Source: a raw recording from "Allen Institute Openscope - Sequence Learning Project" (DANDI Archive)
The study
Head-fixed mice on a running wheel passively watch three 2 s natural movie clips (A, B, C) while two-photon imaging covers four visual cortical areas at two depths each. Random-order sessions before and after training on repeated A-B-C ask whether cortical neurons come to predict a learned sequence, and whether this is common to several areas.

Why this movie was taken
It is one of many recordings, not chosen for its content. Awake male mouse 690567 (148 days, Cux2-CreERT2;Camk2a-tTA;Ai93) had three earlier training sessions; this is 65 min into a random-order session. Area LM, 169 µm deep; GCaMP6f in upper-layer excitatory neurons brightens when a cell fires. Left: fluorescence, fixed contrast. Right: dF/F against each pixel's median in this clip, black 0% to white +35%; flickering speckle is noise. 142 frames, about 0.42 s apart, 0 to 59.32 s; 1.21 µm pixels. Clips or grey change every 2 s; grey starts at 0.8, 14.8, 26.8, 32.8, 46.8, 48.8 and 50.8 s. Mean wheel speed is 25-49 cm/s from 6 to 36 s, 4 at 36-39 s, otherwise 0. Four raw frames are averaged per frame, with smoothing and downsampling, so fast events blur; the authors corrected motion, and bleaching is uncorrected.

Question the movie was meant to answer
Does fluorescence in this field change over time, where, and is any change related to the stimuli or to running?

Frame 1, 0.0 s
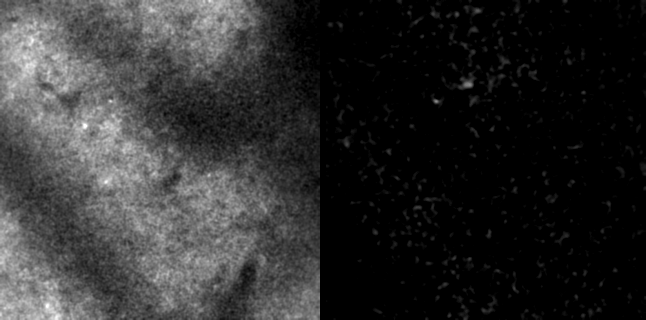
This is the upper cortex of area LM, a higher visual area that receives much of its input from primary visual cortex. Its Cux2-lineage excitatory neurons carry GCaMP6f: spikes open voltage-gated calcium channels, calcium binds the sensor, and fluorescence rises quickly, then decays over hundreds of milliseconds. Somata, dendrites and axons all contribute, so the diffuse glow between cells is mostly neuropil, the pooled signal of many fine processes. The broad dark bands crossing it are probably shadows of surface blood vessels, whose blood absorbs and scatters light; the small, sharp dark gaps may be vessels within the plane. Few somata stand out, as expected if most cells are dim at rest.

The experiment asks whether these neurons follow clip content, expect a learned A-B-C order, or shift with behavioural state. In mouse visual cortex, running often changes response gain through arousal and neuromodulatory input.

At this moment the mouse is still and a clip is on screen, with grey due at 0.8 s. The population looks quiet: only two small spots, close together in the upper-middle tissue, rise modestly above their medians. They may be active cells or processes, but one frame cannot separate brief firing from noise, nor tie it to the clip.

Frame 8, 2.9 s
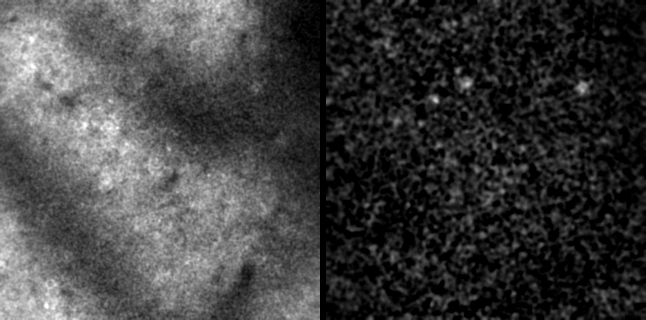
Two neurons or local processes have become active while the mouse sits still before a grey screen. The two upper-middle spots seen at 0.0 s faded by 0.8 s, then returned in the same places: the smaller by 1.7 s, the larger clearly by 2.1 s, and both are still up at 2.9 s. This recurrence and persistence argue against noise; repeated spiking probably kept reloading GCaMP6f with calcium. The larger spot could be a soma, the smaller a process or part of a cell. Grey alone could have released this firing, but so could spontaneous activity.

The neuropil also lifted slightly across the field between 0.8 and 1.7 s and stayed up. Shared input or rising arousal could do this, but so could a small change in light level; the fine tissue structure stays in place, so a change of focus is unlikely.

A third site, to the right, appears only at 2.9 s. The next clip began about 0.1 s earlier, too little time to call this a clip response.

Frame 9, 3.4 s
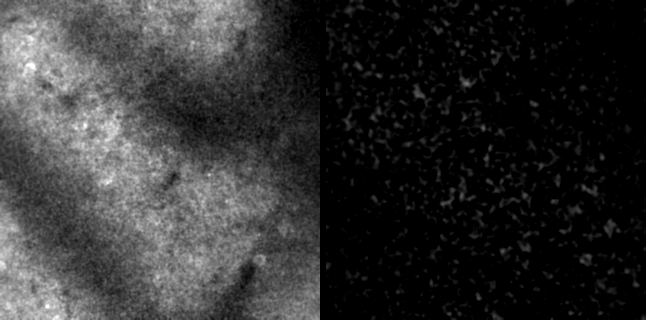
The resting mouse's LM tissue loses its weak activity in one step: both upper-middle sites fade and the shared neuropil signal falls. Between 2.9 and 3.4 s the neuropil dropped by about 5% across the whole field, in open tissue and vessel shadow alike. The right-hand site and the smaller upper-middle spot vanished, while the larger spot left only a weak trace, as GCaMP6f decay after a few spikes allows.

Cell rings, vessel gaps and fine texture keep their places, so the same slice of cortex is in view and a depth shift is unlikely. A fall in shared input is a better candidate, because neuropil fluctuations are coherent over hundreds of micrometres in mouse V1 (PMC5519560); a small change in light level could look the same. Clip A began about 0.6 s ago, so it could have suppressed activity, but one case proves nothing. The wheel is still, so running is not the cause. A ring-shaped soma, its nucleus free of GCaMP6f, shows slightly more clearly beside the lower-right vessel, only a few per cent above its median, so it is probably a resident cell rather than one newly brought into focus.

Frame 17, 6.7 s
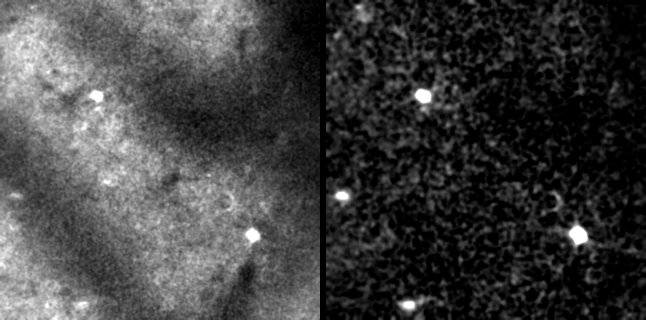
Several neurons begin firing within about half a second of each other as the mouse starts to run. Through 5.9 s the population stays quiet: the change to clip C at 4.8 s brings no field-wide response, and an upper-left structure that is always bright peaks at 4.2 s, before that change, and settles by 5.0 s. By 6.3 s small sites rise at the left edge, the lower left and upper middle. At 6.7 s four sites exceed the dF/F scale, at the left edge, lower left, upper middle and above the lower-right vessel, the last most strongly. The neuropil is slightly higher, and a nucleus-free ring brightens a little near the lower-right cell.

Running-related arousal could raise excitability, as known in mouse visual cortex. These rises come 1.5-1.9 s into the clip, so a late scene in it could have recruited them instead; running began at about the same time, and one case cannot separate the two. The 6.8 s change cannot explain the earlier onset. The surrounding tissue structure does not move, so these are calcium rises rather than cells brought into focus.

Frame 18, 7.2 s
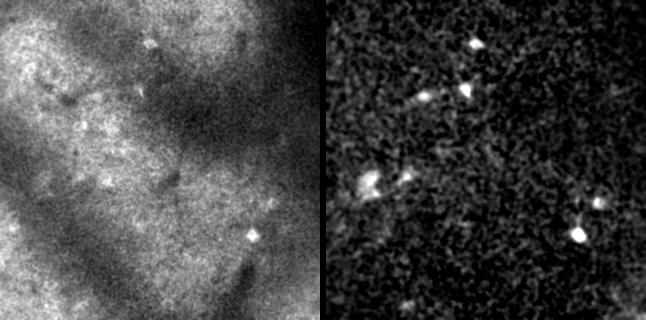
The active set of neurons partly turns over within 0.4 s, while the mouse runs and about 0.4 s after clip A replaces clip C. The soma-sized cell above the lower-right vessel is still strongly up, and the upper-middle cell has fallen to about half its height in the same place. The left-edge and lower-left sites have largely faded, and the nucleus-free ring is lost. New compact sites appear near the top, beside the upper-middle cell and above the lower-right cell, along with an irregular patch on the left, larger than one soma.

New firing in response to the clip is possible, since visual cortex responds well within 0.4 s, but running and spontaneous activity could also drive it. The fades fit GCaMP6f decay after brief firing, as the late clip-C activity dies away. The persisting cells and the fine texture keep their positions, so movement does not explain the turnover. Neuropil rises only slightly, so any recruitment looks sparse rather than field-wide.

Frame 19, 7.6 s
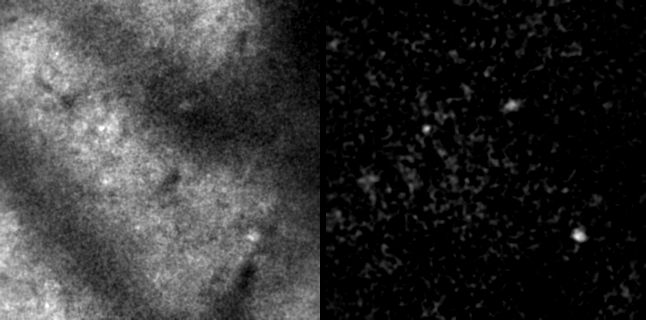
The firing of 7.2 s is dying away, with the lower-right soma the last cell clearly up. It holds its place at about half its earlier brightness, which fits calcium clearing from GCaMP6f. The top and upper-middle sites and the small cell above it are lost, and the irregular left patch keeps only a faint trace, as decay after a few spikes allows. Two new compact sites appear, one in the central-left tissue and one within the vessel shadow, so a little firing continues.

The neuropil drops by about 5% across the whole field. The loss is proportionally the same in tissue and in vessel shadow, and cells and fine texture keep their places, so the slice in view has probably not changed. A fall in shared input is the better reading, though a light-level change could mimic it. The drop at 3.4 s also came about 0.6 s after clip A began, with the mouse still, so running is not required; a brief onset response ending or suppression by this clip is possible, but two cases are few. The one-frame patch and sites at 7.2 s need to repeat before they count as a clip response.

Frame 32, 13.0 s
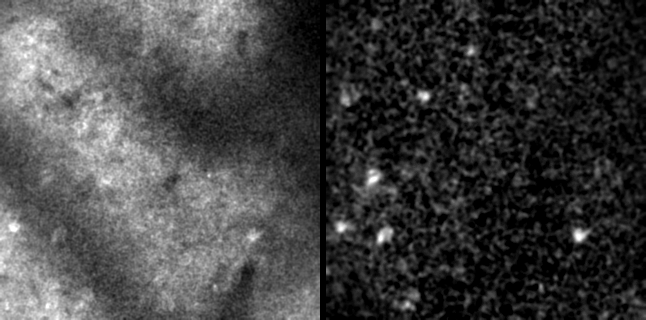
LM neurons begin to fire at matching moments of the same clips, while the mouse runs steadily. The lower-right soma is quiet by 8.4 s, as GCaMP6f decay allows. During clip A an upper-left cell exceeds the dF/F scale at 9.3 s, a scatter of small sites follows at 9.7 s, a cell near the right vessel shadow at 10.1 s, and one beside the lower-right vessel at 10.5 s. At 11.4 s, 0.6 s into clip C, a different upper-left cell and an elongated structure at the top, perhaps a soma with a dendrite, flare. A left-edge cell dominates at 12.2 s.

At 12.6 s, 1.8 s into clip C, the lower-right soma and the upper-middle cell both exceed the scale again, with the lower-left site rising. The same cells fired together at 6.7 s, 1.9 s into the previous clip C. The mouse has now been running for several seconds, so running onset cannot explain the second bout; a preferred scene late in clip C is the better candidate.

By 13.0 s these cells are fading, with brighter neuropil. Clip A has just begun, and the left patch seen 0.4 s into A at 7.2 s is up again in place. Sustained running does not hold the population active: almost nothing is up at 8.8 s.

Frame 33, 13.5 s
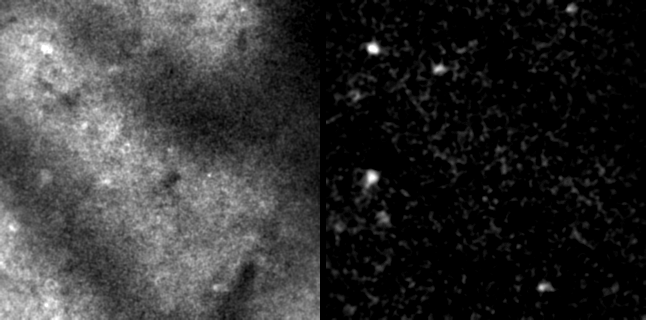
LM repeats part of its earlier response to clip A, 0.7 s after the clip began, as the mouse runs. An upper-left cell rises strongly, together with a compact site beside the lower-right vessel; both also fired at 9.3 s, 0.5 s into the previous clip A. The left-hand patch above the lower-left sites brightens a little further in the same place, as renewed spiking would allow. Another compact site appears near the top. The left-edge cell dims where it stood and the lower-right soma has almost disappeared, as GCaMP6f decay after the late clip-C bout would allow. The faint lower-left patch lies above the earlier site, so it is probably another structure.

The neuropil falls by about 5% across the field even as these cells rise, so this is not general silencing, and the fine texture stays put. The falls at 3.4, 7.6 and 13.5 s all come 0.6-0.8 s after clip A began, which suggests a dip or a fading onset response in shared input. No clear fall followed A's 8.8 s onset, so the link is uncertain.

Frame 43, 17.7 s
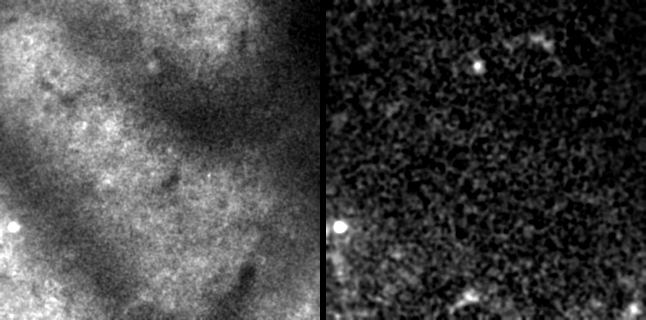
The running mouse's LM neurons finish clip A in a familiar order, go quiet in grey, and flare again with clip C. A cell near the right vessel shadow rises at 14.3 s and one beside the lower-right vessel at 14.7 s, 1.5 and 1.9 s into A; the same two cells rose 1.3 and 1.7 s into the previous A. A central-left cell fires at 15.1 s, 0.3 s after grey begins, perhaps in response to the clip ending. At 15.6 s a small group of fine, spotty processes rises near the centre, and at 16.4 s almost nothing does, though running continues.

At 17.2 s, 0.4 s into clip C, the elongated top structure of 11.4 s and a brighter close neighbour exceed the dF/F scale; it flared 0.6 s into the previous C. A left-hand site rises too. By 17.7 s these have faded, a left-edge cell exceeds the scale where one dimmed at 13.5 s, and an upper-middle cell and an elongated bottom structure rise. The bottom structure was also up at 11.8 s, 1.0 s into clip C.

Neuropil climbs from 16.8 to 17.7 s, most at lower left, so shared input to LM probably rises with the clip. Repetition in matching order makes visual drive the best reading.

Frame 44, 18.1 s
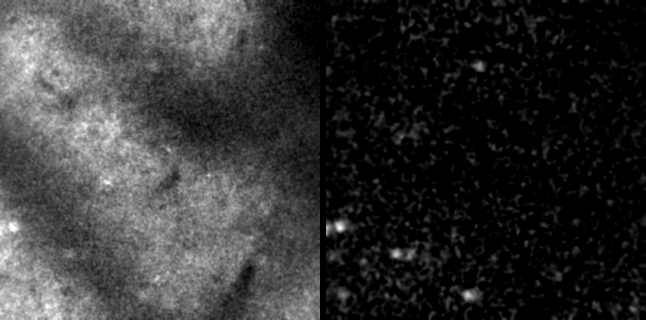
The LM cells that fired at 17.7 s are now mostly fading, while one small lower-left site takes over as the mouse keeps running, 1.3 s into clip C. The left-edge cell drops from above the dF/F scale but holds its place, as do the dimmer upper-middle cell and the compact part of the bottom structure, whose arm is lost. The arc at the top, a remnant of the flare just after the clip began, disappears. GCaMP6f decay after short bouts would do all of this. The new site, a close pair of spots inside the vessel shadow, was only a faint rise at 17.7 s in its left member, so it probably began firing then; the pair could be two cells or one cell and its process.

The neuropil falls by about 4-5% across the field. Cells and fine texture stay in place, so this is more likely a drop in shared input, or in light level, than a new depth. It comes 0.9-1.3 s into clip C, later than the falls that followed clip A, so no single delay after a clip change describes them.

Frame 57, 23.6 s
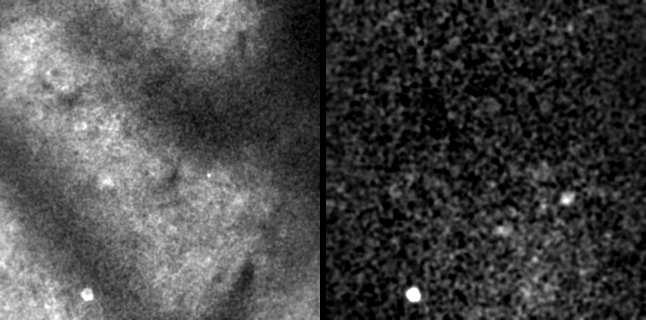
LM responds to each new clip differently, strongly to C and B and hardly to A, while the mouse keeps running. Late in clip C, at 18.5-18.9 s, a lower-left site rises modestly, with only faint traces of the lower-right soma and left edge: a weak version of the set that fired late in C at 6.7 and 12.6 s. At 19.4 s, 0.6 s into the next clip C, the elongated top structure exceeds the dF/F scale and is still up at 19.8 s. This is its third bout within a second of a clip-C onset. This time the late set does not fire, and neuropil is lowest at 20.6 s.

From 21.0 to 22.7 s, through clip A, almost no cell is up, so neither running nor a clip guarantees firing. At 23.1 s, 0.3 s into the first clip B of this recording, a compact lower-left cell far exceeds the scale and holds there at 23.6 s, probably from vigorous spiking, with two weaker sites at right. Neuropil rises about 5% across the field, most at lower right. Rapid recruitment after two quiet seconds makes clip drive likely, though one case of B cannot show it.

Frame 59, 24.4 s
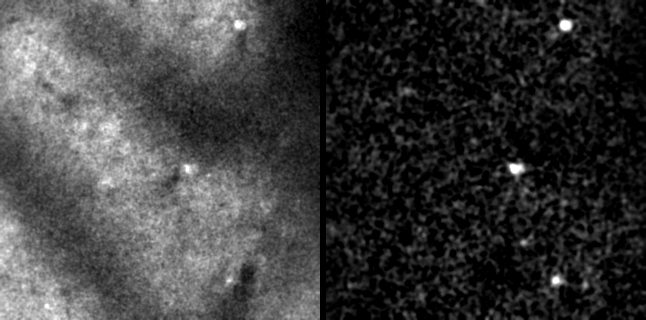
LM firing passes to a new small set of neurons late in clip B, 1.2-1.6 s after its onset, while the mouse keeps running. The vigorously active lower-left cell collapses to a faint remnant in place by 24.0 s and is gone at 24.4 s, as GCaMP6f decay after a burst allows. The stronger right-hand site also dims in place.

A soma-sized cell near the top brightens at one position across both steps, which suggests continuing spikes. At 24.4 s a central cell joins it above the dark gap, with another compact site beside the lower-right vessel. The elongated central site at 24.0 s lay across the gap, so it is probably another structure, active just before its neighbour.

Neuropil falls by about 3% over these two steps as the cells rise, so recruitment is sparse, and shared input and single cells need not change together. Different cells early and late in one clip would follow if each prefers a different scene.

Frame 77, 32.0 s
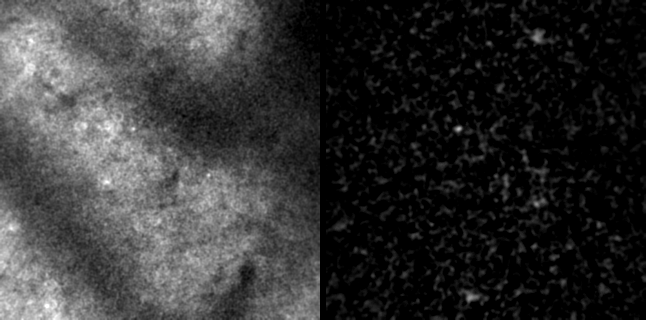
LM replays recognisable responses to clips C and B as the mouse runs, separated by quiet moments. At 25.2 s, 0.4 s into clip C, the neighbour of the top structure flares where it did at 17.2 s. At 26.5 s, 1.7 s into C, the lower-right soma and the left-edge site exceed the dF/F scale, and the lower-left site joins by 26.9 s: the late clip-C set of 6.7 s again, begun before grey at 26.8 s. A small right-hand site outlasts it through the grey, and an elongated central structure flares late in grey at 28.6 s.

Clip B then recruits the lower-left cell of 23.1-23.6 s, faintly at 29.0 s and far above scale at 29.4 s, 0.6 s in. At 30.3 s, 1.5 s into B, the central cell of 24.4 s returns, after 1.6 s last time, with a left-edge and a lower-left cell. At 30.7 s the 28.6 s structure joins beside it. Clip C brings the top structure back at 31.1-31.6 s, within a second of onset for the fifth time running. By 32.0 s these cells have faded, consistent with GCaMP6f decay.

Firing tied to clip and moment fits neurons driven by particular scenes, as in V1, where natural clips evoke sparse, precisely timed episodes (PMC8397750). The 28.6 s flare in grey shows that other activity is mixed in.

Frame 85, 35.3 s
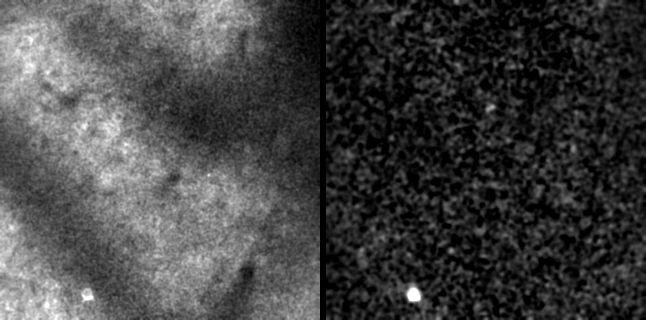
LM's running-time responses repeat once more: the late clip-C set, a cell at the start of grey, then the clip-B cell. At 32.8 s, just as clip C ends, the upper-middle cell exceeds the dF/F scale and the lower-right soma and lower-left site rise with it, as at 6.7 and 12.6 s. All are lost by 33.2 s, when a central-left cell fires 0.4 s into grey. The same cell rose 0.3 s into grey at 15.1 s and weakly 0.5 s into grey at 27.3 s, so it may respond to a clip ending. From 33.7 to 34.5 s no compact site stands out, so the quiet is confined to the later grey.

At 34.9 s, 0.1 s into clip B, the lower-left cell is still silent; at 35.3 s it far exceeds the scale, probably from a burst of spikes. It has now flared 0.3-0.6 s into all three presentations of B while the mouse ran, whether grey or a clip came before, so clip B itself rather than a return from grey is the likely drive. Neuropil lifts by about 4-5% too, more on the right, away from that cell, as it did after the earlier onsets of B; shared visual input could drive both.

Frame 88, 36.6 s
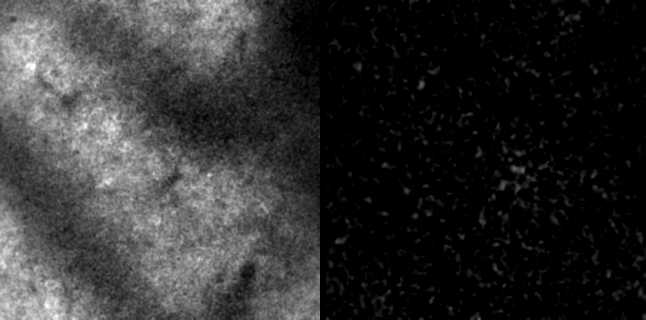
LM completes its clip-B sequence for a third time, then the shared signal drops as the mouse slows. By 35.8 s, 1.0 s into B, the lower-left cell has faded to a weak trace, as GCaMP6f decay after a burst allows, while a cell beside the central dark gap flares with smaller rises to its right; a structure at that spot was up 1.2 s into B at 24.0 s. At 36.2 s it is dimmer in place and the close neighbour of 24.4 and 30.3 s is up, 1.4 s into B, more weakly than before. This order, lower-left cell, gap cell, then central cell, is best explained by successive scenes driving different neurons.

By 36.6 s only faint remnants survive, and neuropil falls by about 5% to below its median. The wheel has slowed, so loss of running-related arousal could contribute, and the end of the clip-B drive could too. The drop is proportionally uniform and cells and fine texture keep their places, so a change of depth is unlikely. The clip continues until 36.8 s, so a stimulus change did not trigger it.

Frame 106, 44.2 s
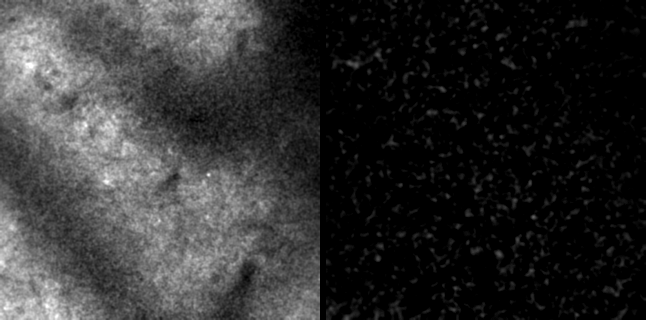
LM's upper-layer neurons stop answering the clips as the mouse slows and stops. Clip B plays at 36.8 and 38.8 s, but its lower-left and central cells stay silent; clip C follows at 40.8 and 42.8 s without the top structure or, at the first C's end, the late set. Only isolated, weaker sites appear: a left-hand cell at 37.4 s, a central site at 38.7 s and again at 40.0 s, and a small streak at the top at 40.4 s. A bright upper-left structure also waxes at 38.7 and 42.1 s.

Lower arousal after running is a good candidate. In other recordings, locomotion makes single-neuron responses across mouse visual areas more reliable (PMC8967903). Repetition of the same clips could also reduce responses, and eye position is unknown. Weak firing may go unseen, because one or two spikes are often missed in population imaging (PMC8060029).

Neuropil behaves differently. It partly recovers by 37.4 s, is raised from 39.5 to 41.2 s, low at 42.1-42.9 s, back near its median at 43.3-43.8 s and slightly low at 44.2 s. These swings occur with the wheel nearly or fully still, so they are not tied to running speed.

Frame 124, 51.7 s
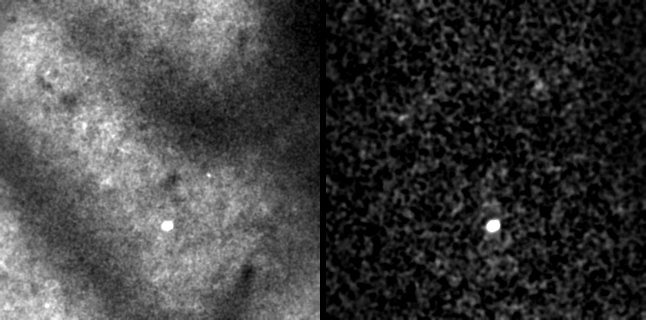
LM neurons resume strong firing with neither a clip nor running to drive them. The population stays almost silent through the last clip C and the start of a long grey period: neither the top structure nor the late set answers the clip at 44.8 s, and the central-left cell that fired at earlier grey onsets does not fire at 46.8 s. Only the always-bright upper-left structure rises, at 44.6 s. At 50.9 s a cell at the left edge of the field far exceeds the dF/F scale and has mostly faded by 51.3 s. At 51.7 s a soma-sized cell below the central dark gap does the same, probably from a burst of spikes, with two much weaker sites in the upper tissue.

Grey has lasted over 4 s, and the 50.8 s boundary was grey to grey, so a clip-offset response is unlikely. Spontaneous cortical activity is a better candidate, perhaps with a brief arousal change that the wheel would miss.

Neuropil lifts by about 3% across the field from 50.9 to 51.7 s, so shared input may be rising as these cells fire. Such unprompted bursts are a different kind of activity from the clip-timed firing seen during running.

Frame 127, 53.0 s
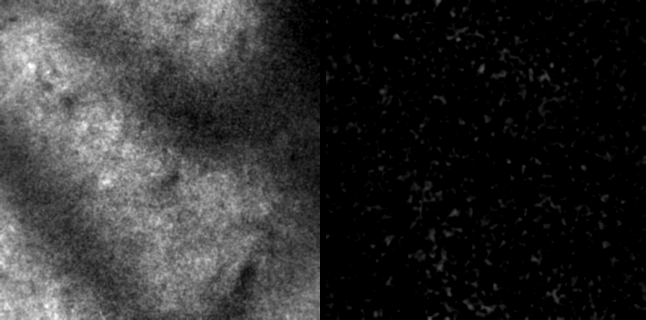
A third LM neuron fires soon after the first two, still in grey and with the wheel still, which supports spontaneous activity. By 52.2 s the flaring cell below the central gap has dimmed in place, while a soma-sized cell below it rises strongly. At 52.6 s the first leaves only a faint remnant and the second has gone. The first cell's stepwise fade fits GCaMP6f decay after a burst; the second cell's one-step loss could follow just a few spikes. Two nearby cells in sequence could share input, but one case may be chance.

Neuropil slips by about 2% by 52.6 s, then falls below its median across the field at 53.0 s, about 0.1 s after clip B replaced grey. The decline began before the clip, so the clip did not start it; a fall in shared input after the spontaneous bout is more likely. Cells and fine texture stay in place, which argues against a depth shift. No cell has yet responded visibly to the clip.

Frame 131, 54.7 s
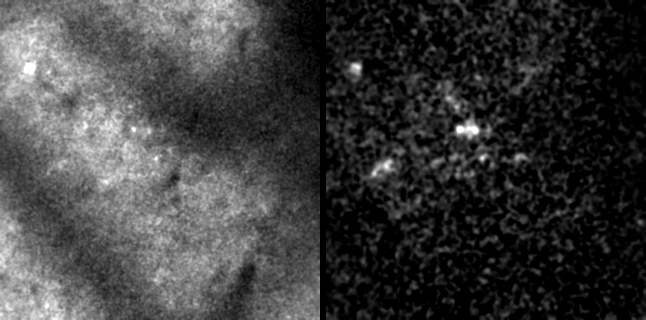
LM leaves its lull by handing activity between brief single sites, then several sites rise together late in clip B, with the wheel still. Neuropil recovers across the field by 53.4 s, when one compact site left of the central gap rises weakly, 0.5-0.6 s after grey ended. The lower-left cell that flared at this moment of B during running stays silent. At 53.9 s only a left-edge site is up, where the 50.9 s cell fired, and it too is lost by 54.3 s, as GCaMP6f decay after a few spikes allows.

An upper-middle pair and a left patch appear faintly at 54.3 s and strengthen in place by 54.7 s, which suggests continuing spikes. The pair exceeds the dF/F scale and lies where fine, spotty processes rose in grey at 15.6 and 27.8 s, so it could be processes of one neuron; the elongated patch may be a soma with a dendrite. The persistently bright upper-left structure rises too.

Late clip content could recruit these sites, but none fired late in B during running, and the pair was active in grey, so spontaneous activity is the better guess. Running is clearly not required for several sites to be active together.

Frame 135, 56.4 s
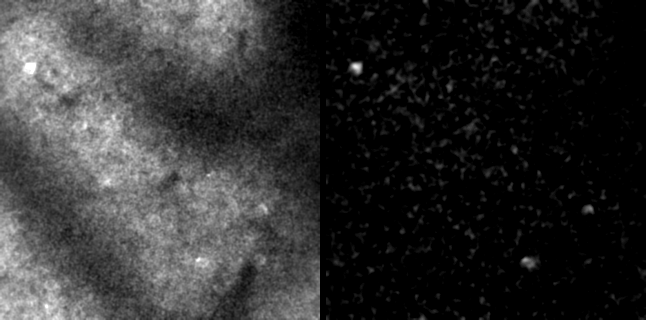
The firing of 54.7 s proves short-lived, and a different LM neuron then bursts in clip A while the mouse sits still. The upper-middle pair and left patch leave only weak traces at 55.1 s, 0.3 s after the clip change, and are gone by 55.5 s, as GCaMP6f decay allows. By 56.0 s a soma-sized cell beside the lower-right vessel, silent one frame earlier, far exceeds the dF/F scale. It dims sharply in place by 56.4 s, which fits a brief burst of spikes. A smaller site near the right vessel shadow persists in both frames. The cells that followed clip A during running do not fire, and this cell did not fire in those presentations, so spontaneous input is a likelier cause than a preferred scene.

Neuropil falls by 55.5 s, recovers at 56.0 s and falls again by 56.4 s, with no matching stimulus change or running. Shared input or light level could vary this way; the fine tissue structure does not shift. The upper-left structure in the 54.7 s activity is persistently bright; it dims at 55.1 s and returns, so it is a poor guide to new firing.

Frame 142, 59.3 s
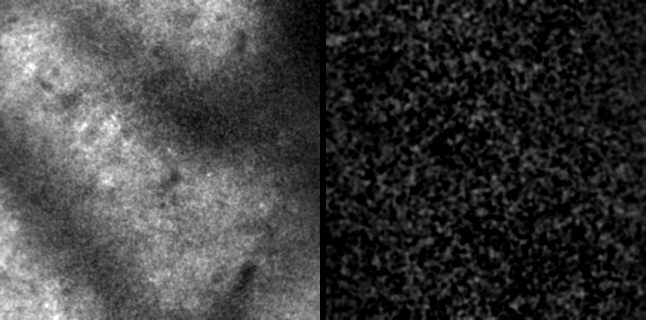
One LM neuron outlasts its neighbours, then the population goes quiet with the mouse still. The right-hand cell near the vessel shadow, weakly up since 56.0 s, nearly doubles in place at 56.8 s, which suggests further spiking begun before that clip change. The lower-right cell has gone by then, and the right-hand one by 57.2 s, as GCaMP6f decay after short bursts allows. Little is up at 57.2 or 58.1 s although clip A is playing again.

The persistently bright upper-left structure dims by 57.2 s, returns at 58.5 s and fades again by 58.9 s; repeated firing is possible. At 59.3 s, 0.4 s into clip B, neuropil lifts by about 4% across the field with no cell standing out. The lower-left cell that marked this moment of B during running stays silent. The lift reaches into the vessel shadows in proportion, as either shared input or a change in light level would.

Activity here has been sparse throughout. It followed the clips while the mouse ran, and lost that tie once the mouse stopped.

